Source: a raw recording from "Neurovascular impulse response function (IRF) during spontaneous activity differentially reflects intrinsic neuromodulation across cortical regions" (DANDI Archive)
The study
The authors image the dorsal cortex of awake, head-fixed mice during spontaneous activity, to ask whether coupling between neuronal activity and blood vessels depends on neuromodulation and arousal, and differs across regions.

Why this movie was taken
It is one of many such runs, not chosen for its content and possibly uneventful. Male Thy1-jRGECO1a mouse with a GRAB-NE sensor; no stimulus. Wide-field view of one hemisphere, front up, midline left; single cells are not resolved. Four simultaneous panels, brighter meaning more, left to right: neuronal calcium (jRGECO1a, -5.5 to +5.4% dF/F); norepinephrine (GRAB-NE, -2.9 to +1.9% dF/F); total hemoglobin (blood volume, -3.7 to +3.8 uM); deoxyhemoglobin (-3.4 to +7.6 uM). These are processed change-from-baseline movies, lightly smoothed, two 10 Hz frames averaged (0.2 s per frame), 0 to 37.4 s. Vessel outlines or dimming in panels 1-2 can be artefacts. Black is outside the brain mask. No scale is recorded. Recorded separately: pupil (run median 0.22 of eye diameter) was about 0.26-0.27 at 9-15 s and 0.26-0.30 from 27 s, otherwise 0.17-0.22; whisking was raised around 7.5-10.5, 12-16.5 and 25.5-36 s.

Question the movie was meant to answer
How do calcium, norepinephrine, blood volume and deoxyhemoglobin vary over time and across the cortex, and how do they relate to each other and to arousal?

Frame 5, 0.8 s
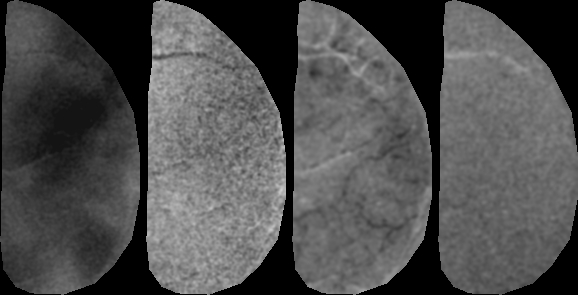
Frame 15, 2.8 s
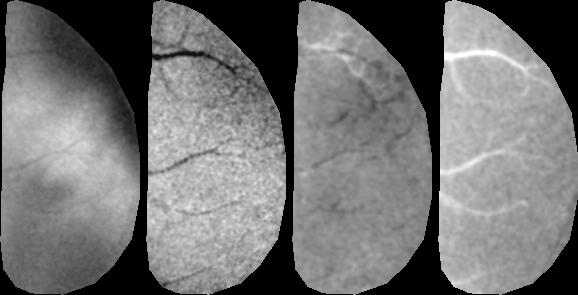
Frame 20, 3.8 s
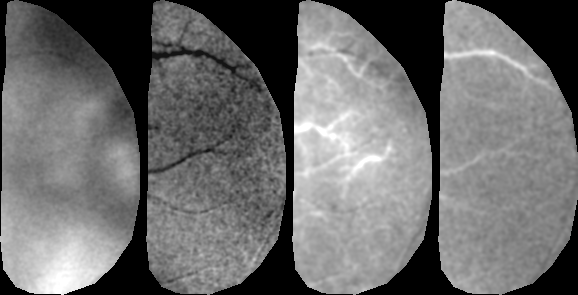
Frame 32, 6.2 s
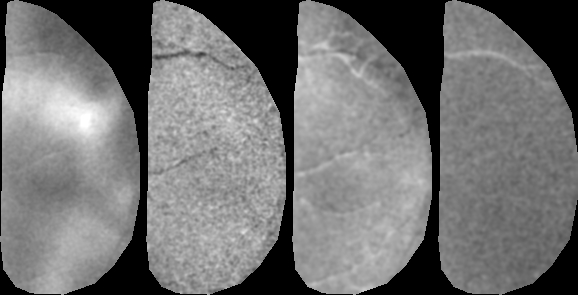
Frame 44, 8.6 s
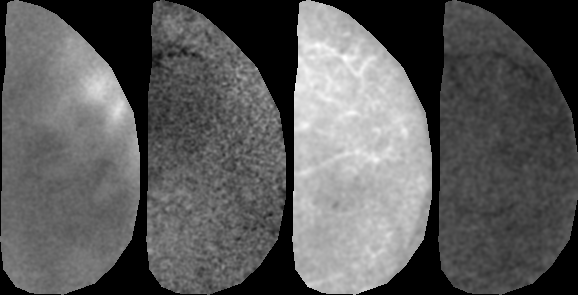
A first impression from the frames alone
One arteriole dilates in its central segment only, while its lateral, probably upstream, segment stays low in volume. Seen: at 3.2 s the lateral part of this vessel is a dark curve in total hemoglobin. At 3.8-4.2 s its central part becomes the brightest vessel in the cortex, but the brightness ends abruptly partway along, and short lateral remnants are still dark at 5.2-6.2 s. The lateral part can be detected and can fill, because the whole trunk is bright at 23.4 and 26.6-26.8 s. The lateral part crosses anterolateral cortex, where calcium was in a trough at 2.8-5.2 s, while central neurons had been active. Known: dilation usually conducts upstream along the endothelium to raise supply. Inference: conduction stopped at an active/quiet border, or local constrictor tone cancelled it, so tone may be set segment by segment. The notes treat this as ordinary filling of central arterioles.

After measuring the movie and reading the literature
Brain artery swelled unevenly along its length
In one of 13 spontaneous rises in blood volume, the middle of a surface brain artery filled about three times as much as its outer stretch; the outer stretch was not shut off, but looked absent because it rose from dark only to the grey of the tissue around it.

The first reader saw an arteriole whose centre lit up while its lateral, probably feeding, part stayed low, and proposed that conducted dilation had stopped at a border between active and quiet cortex.

The uneven filling is real, in one event. One continuous vessel gained at least 3.3 uM total hemoglobin centrally and 1.1 laterally around 4 s. Against neighbouring tissue the edge is about 5 px wide and stays in place from 3.2 to 5.6 s.

But the lateral part was not silent. It climbed from -0.84 to +1.38 uM within 0.8 s and fell back; at 4.0-4.2 s its contrast rise exceeded all 758 vessel-free control paths. It began darker than tissue and rose only to about tissue level, so it merged with the grey. For its own tissue the lateral response was ordinary; the central one was high.

The proposed cause is not supported. Calcium changes over 75 px or more along the vessel, not at the edge, and a pulse broke the lateral trough at 3.2 s. Over 13 rises in two recordings of this mouse, prior calcium difference does not significantly predict the asymmetry (rho 0.36-0.37, p about 0.2). Gap-junction block or diameter imaging, the tests it needs, cannot be run here.

Frame by frame, local coupling does better: central-minus-lateral blood volume follows the calcium difference by 1.0 s in both recordings, and with the event left out. It does not explain everything: vessel contrast beyond tissue loses this link in the main movie once the event is removed (r 0.00), and kernel models miss the event's asymmetry. Central rises were at least twice lateral in 3 of 13, and smaller in 2 of 13.

The edge lies at the tightest bend. A step of 0.5 uM or more recurs there in 5 of 13 rises, is under 0.3 in 8, and elsewhere is sometimes larger or reversed. Anatomy or optics may set it. The large vein crosses elsewhere.

Conduction remains undecided. The lateral part lags by 0.24 s here, but only 1 of 8 rises shows this clearly and one shows the opposite. Another mouse has one arteriole that fills centre first, in a clip that starts mid-rise.

Graded, spatially limited pial dilation is already described for evoked activity (PMC12337775), retrograde spread too (PMC7481125), and segmental resting vasomotion (PMC12361817). The dataset record does not discuss segments; its paper was not found. Clipped 8-bit, 0.2 s averaged excerpts limit amplitudes and lags. What is left is the step near the bend.

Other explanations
1) Conduction stopped, or cancelled by local tone, at an active/quiet calcium border (first reader): about 6%. For: sharp edge, early lateral fall-off. Against: the lateral ridge does rise; calcium changes over 75 px or more; the edge stayed put while calcium changed; asymmetry is not predicted by calcium in 13 rises. The decisive test (diameter, gap-junction block) cannot be run here.
2) The sharp edge is anatomical or optical (bend, branch, change of calibre or depth) on top of a graded response: about 20%, can coexist with the best explanation. For: the tightest bend in the centreline is px 44-49, at the edge; a step of 0.5 uM or more, same sign, occurs there in 5 of 13 rises (main 4.2, 13.8; rec_16123978 3.2, 10.8, 33.6 s). Against: it is under 0.3 in 8 of 13, in 9 of 13 the largest step lies more than 4 px from the bend (including 4.2 s, where it is at px 51), and at 23.4 and 27.2 s the largest step has opposite sign. The bend position in the second recording was set by eye. The main vein crosses at px 60-65, not at the edge; weak deoxy signal along px 0-35 leaves some lateral vein contamination possible.
3) Upstream conduction with decay: about 20% as the main cause of the lateral rise; overlaps with the best explanation. For: the 0.24 s lag; in rec_16124022 one arteriole reaches half-rise centrally at 0.18 s, mid 0.42, root 0.61, but that clip starts mid-rise, is clipped centrally, and all peak at 1.2 s. Against: no consistent direction in 8 rises.
4) Two different vessels: about 3%.

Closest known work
Nearest: PMC12337775 (opened in passages): in awake mice, evoked pial dilation, also seen as widefield HbT, spreads at 4.13 mm/s and decays gradually over more than 1 mm from active sites; without endothelial Cx37/Cx40 it decays more steeply. Same: graded, spatially limited arterial response. Differs: evoked, averaged over vessels; a fixed step in one vessel is not mentioned in the passages read.
PMC7481125 (opened in passages): retrograde pial dilation in awake mice, 1.15 mm/s (HbT 1.6 mm/s). Evoked, conducted.
PMC12361817 (opened in passages): its introduction calls resting vasomotion patchy, a 'local rhythmic dance' of individual segments. No neuronal calcium.
Abstract only: PMC6286957, PMC8270975.
Left as new: only a sharp step near a bend in one spontaneously active arteriole, clear in one event.

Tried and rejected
Processing artefact: clipping understates central rises and so cannot create the lateral deficit, but it hides true ratios in large events; in the main movie at 23.4 s 64% of lateral pixels are clipped as well. Smoothing (1.5 px) would blur an edge, not sharpen it. Subtracting flanks does make the edge look sharper than total HbT (39 px). 0.2 s averaging limits every lag to about one frame. The clips are 37 s excerpts of runs eight times or more longer... the main one was drawn from the half with most pupil change, so event frequency cannot be generalised. HbT is not diameter.
Vein masking at the edge: vein crosses elsewhere. Two vessels: continuous. General lateral lag: 1 of 8 clear, 1 of 8 clearly opposite; an earlier bootstrap over positions only understated the error. First control paths crossed vessels and were inconclusive; vessel-free controls replaced them. Calcium/NE kernel model misses the asymmetry. Lateral unusually low for its tissue: no, residuals -0.18 to +0.46; the central segment is unusually high, up to 1.15 against 0.65 elsewhere.

